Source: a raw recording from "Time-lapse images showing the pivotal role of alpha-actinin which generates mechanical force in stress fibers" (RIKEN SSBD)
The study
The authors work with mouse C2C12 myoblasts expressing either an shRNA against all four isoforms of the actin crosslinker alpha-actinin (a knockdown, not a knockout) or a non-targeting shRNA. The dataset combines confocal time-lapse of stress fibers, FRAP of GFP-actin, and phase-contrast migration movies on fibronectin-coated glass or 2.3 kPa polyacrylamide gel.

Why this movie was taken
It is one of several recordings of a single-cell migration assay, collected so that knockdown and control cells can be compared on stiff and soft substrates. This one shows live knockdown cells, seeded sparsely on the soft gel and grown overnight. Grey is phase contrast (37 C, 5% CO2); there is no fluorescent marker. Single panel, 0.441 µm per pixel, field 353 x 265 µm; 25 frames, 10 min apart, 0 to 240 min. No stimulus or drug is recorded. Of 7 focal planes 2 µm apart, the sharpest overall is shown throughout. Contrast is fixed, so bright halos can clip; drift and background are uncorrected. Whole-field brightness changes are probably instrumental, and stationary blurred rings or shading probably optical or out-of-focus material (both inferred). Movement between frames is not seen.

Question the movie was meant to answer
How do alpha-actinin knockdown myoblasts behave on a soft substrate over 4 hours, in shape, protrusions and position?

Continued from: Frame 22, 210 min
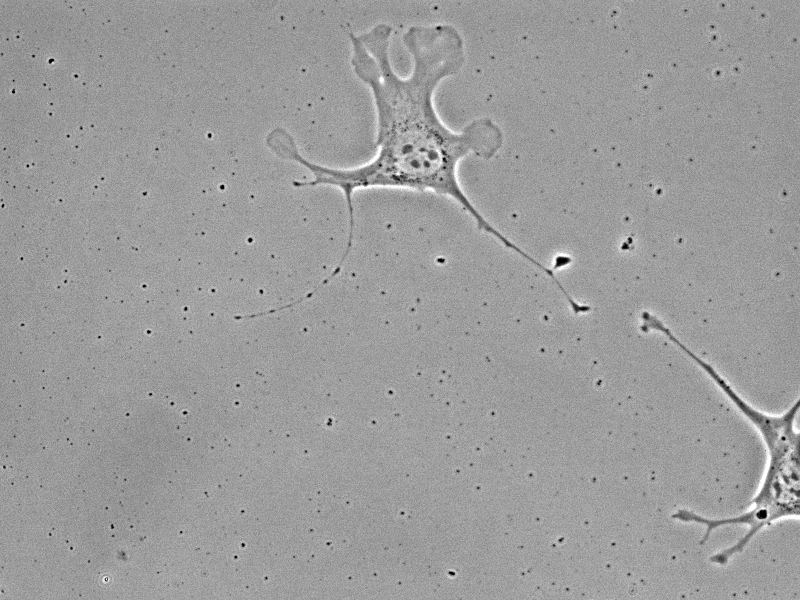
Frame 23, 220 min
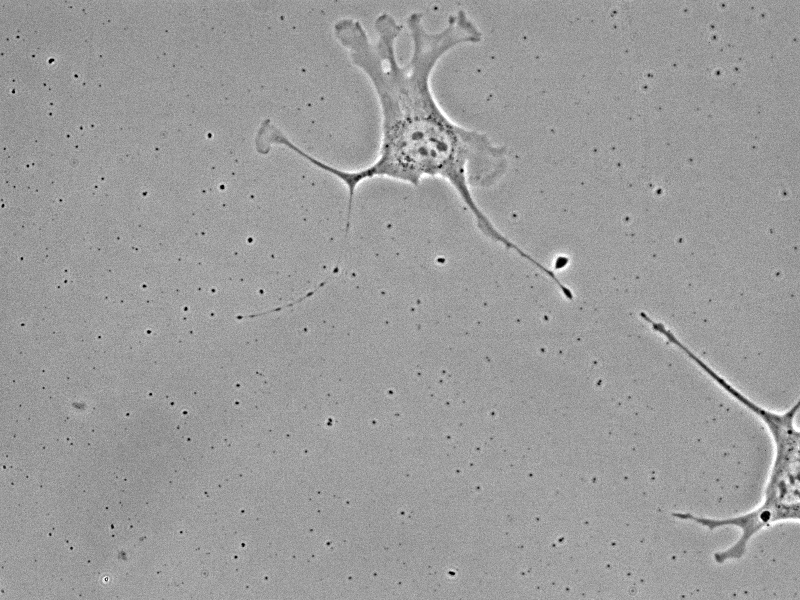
The cell is losing hold of its rear as the body moves flankward. The beaded arm's thread has parted or thinned below visibility over about 14 µm, leaving a tapered stump. The outer 48 µm string of beads stays exactly in place, supporting attachment along its length, so tension probably broke or drained the thread before its adhesions let go. The far arm's tip withdrew about 9 µm and condensed from a forked lobe into a dense knob. As resistance fell, the nucleus moved about 7 µm, mostly flankward, without clear rotation.

The front is more divided, so my view that two lobes were strengthening it while the arm failed was premature. The wider lobe caved in between two arms, while the sheet at the failed arm's base grew about 14 µm into a blunt arm, leaving four fingers. Contraction probably drew in loosely gripped edge. The paddle flattened into a thin, folded fan, so protrusion there continues.

The second cell's tip narrowed, and the gap has widened to roughly 32 µm.

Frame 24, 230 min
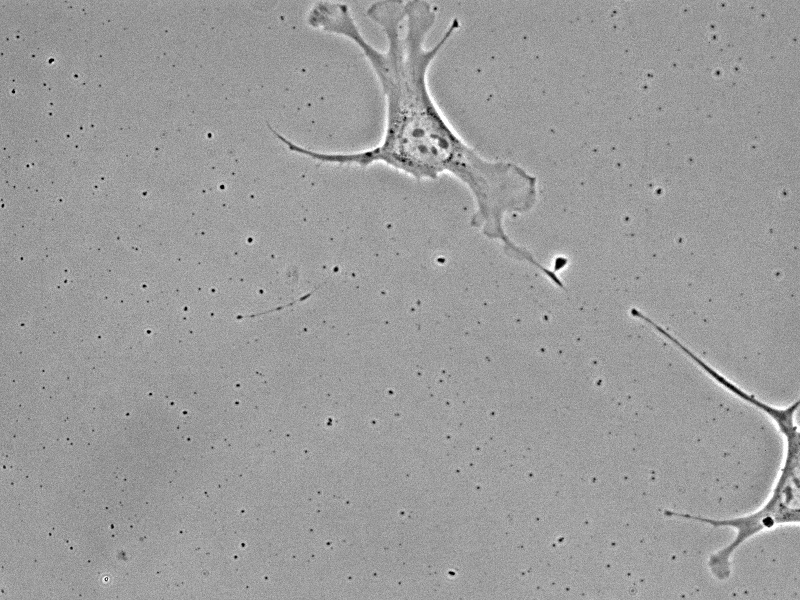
The cell is building a new broad lamellipodium on the far-arm side, away from the flank. The folded fan advanced about 13 µm, filled the cleft beside the far arm and took in that arm's base, probably because branched actin spread into it. The arm's tip gave up another 6–7 µm, its knob stretching into a spindle with a trailing thread.

The flank fingers have diverged. The outer one gained about 12 µm, the middle pair fanned out to the field edge, and the fourth shrank to a dense-tipped strand. The side arm opposite the new sheet also collapsed to a point, fitting competition for actin or adhesion.

With the beaded stump absorbed into the rear edge, one tether is gone, yet the nucleus moved only 1–2 µm. Losing rear hold is therefore not enough to carry the body flankward, probably because the new sheet pulls back. In the abandoned string, inner beads have merged or slid into one larger bead, so it was not as fixed as I thought. The second cell remains about 32 µm away.

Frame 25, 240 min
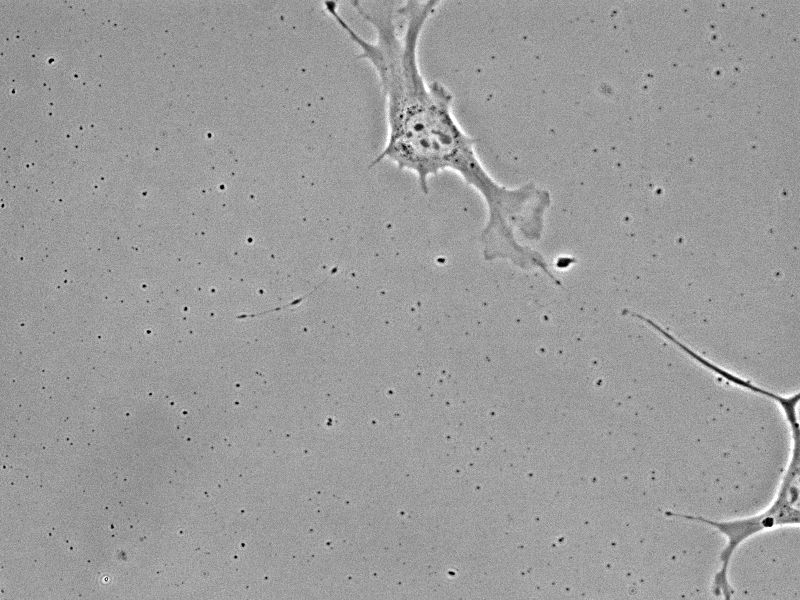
The cell has given up its side arm and is putting more membrane into the far-arm front. The pointed arm, about 50 µm long at 230 min, has shrunk to a short spike, so its tip adhesion probably let go and stored tension pulled it in. The nucleus still moved only about 2 µm, as the opposed flank and far-arm fronts probably kept it in place.

The far-arm sheet gained about 5 µm sideways, while another flat lobe spread roughly 15 µm along the arm, reducing its spindle to a thin strand whose tip holds. On the flank, the outer arm narrowed to a dense-tipped strand and the fourth finger is no longer separate; a small ruffle appeared nearer the nucleus.

The abandoned string's thread is visible again to its inner speck, so it was probably thinned rather than severed there. The second cell ends about 32 µm away, without contact. Low alpha-actinin thus permits vigorous protrusion here. No single sheet lasted, yet the flank has been the main leading side since about 50 min and the body has followed it; only controls can show whether the knockdown makes the sheets unstable.

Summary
This alpha-actinin-depleted myoblast moves by extending several protrusions at once and shifting its body as some hold and others fail. At 0 min it was stretched between anchored arms with no single front. By 30 min it had a broad lamellipodium beside the arms; by 60 min that had collapsed and a flank front had grown. The flank front split into straps by 90 min, and a fan beside the nucleus grew by 120 min. Flank sheets then regrew, joined and parted through 190 min, and a broad far-arm sheet grew by 230 min. Single sheets came and went, but the flank stayed the main leading side from about 50 min. Branched actin growth probably drives these sheets, while cortical tension probably draws in weakly gripped edges.

Tails released piecemeal, often draining to threads before letting go. The third arm thinned to a thread at 60 min, and its bead was reeled in about 37 µm, reaching the neighbouring arm at 170 min. The long process gave way between 100 and 110 min, its tip still joined by a thread and taken back by 140 min. The beaded arm thinned or parted only at 220 min. The nucleus moved about 53 µm net in 4 h, mostly flankward after 60 min, slowing at the end as fronts pulled in opposite directions.

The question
The movie answers partly. It describes one knockdown cell well: it stays spread and branched, protrudes vigorously, keeps changing sheets and still moves. The frames at 0, 60, 140, 190 and 240 min show the changing arms and sheets. The nucleus moved about 13 µm/h net, over a roughly 85 µm path summed from 10-min steps, so movement was moderately direct despite the front switching. The beaded arm's tip stayed within about 8 µm of one spot for the whole 4 h, which shows slow rear release.

It cannot show whether unstable fronts or slow release come from the knockdown. In other work, depleting alpha-actinin softens stress fibers, lowers traction and impairs adhesion maturation [PMC11347286], which would fit weakly gripped sheets. But neither behaviour is unique to the knockdown: in two control recordings on the same soft gel, one cell held a tail over 200 µm long for about 2 h before it snapped, fronts also split into fingers, and another cell reversed its direction late on. Stress fibers, adhesions and gel deformation are not visible, and one tracked cell cannot give a rate for the population.

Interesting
1. The nucleus turned about 175° in one sense between 10 and 90 min, then slowed, adding roughly 70° in the same sense by 240 min. Uneven microtubule-motor or actin pull could turn it. I am confident of the rotation and its slowing, less of each angle, because nucleoli are imperfect landmarks. Label chromatin, image faster, compare controls and inhibit dynein.

2. The cell left a beaded, adherent string about 47 µm long, still present at 240 min, whose beads had shifted or merged. Similar strings appear in other knockdown recordings of the set. It could be a retraction fiber beading under membrane tension, as raised tension makes membrane tubes swell into mobile beads [PMC9950420], or a migrasome-bearing trail. The string is clear; its identity is a guess. Use a membrane dye, tetraspanin-4 and integrin labels, and check for a remaining connection.

3. The late far-arm sheet spread on the side facing the second cell, yet this cell's own tip drew back as the other cell's arm crept forward, leaving a gap of about 32 µm. Keratocytes on 1–2 kPa gels often turn before touching, their gel displacements overlapping at about 45 µm [PMC6396918]. Confidence is low: this is one encounter, without contact, in another cell type. Traction microscopy, many cell pairs and stiffer gels would test it.

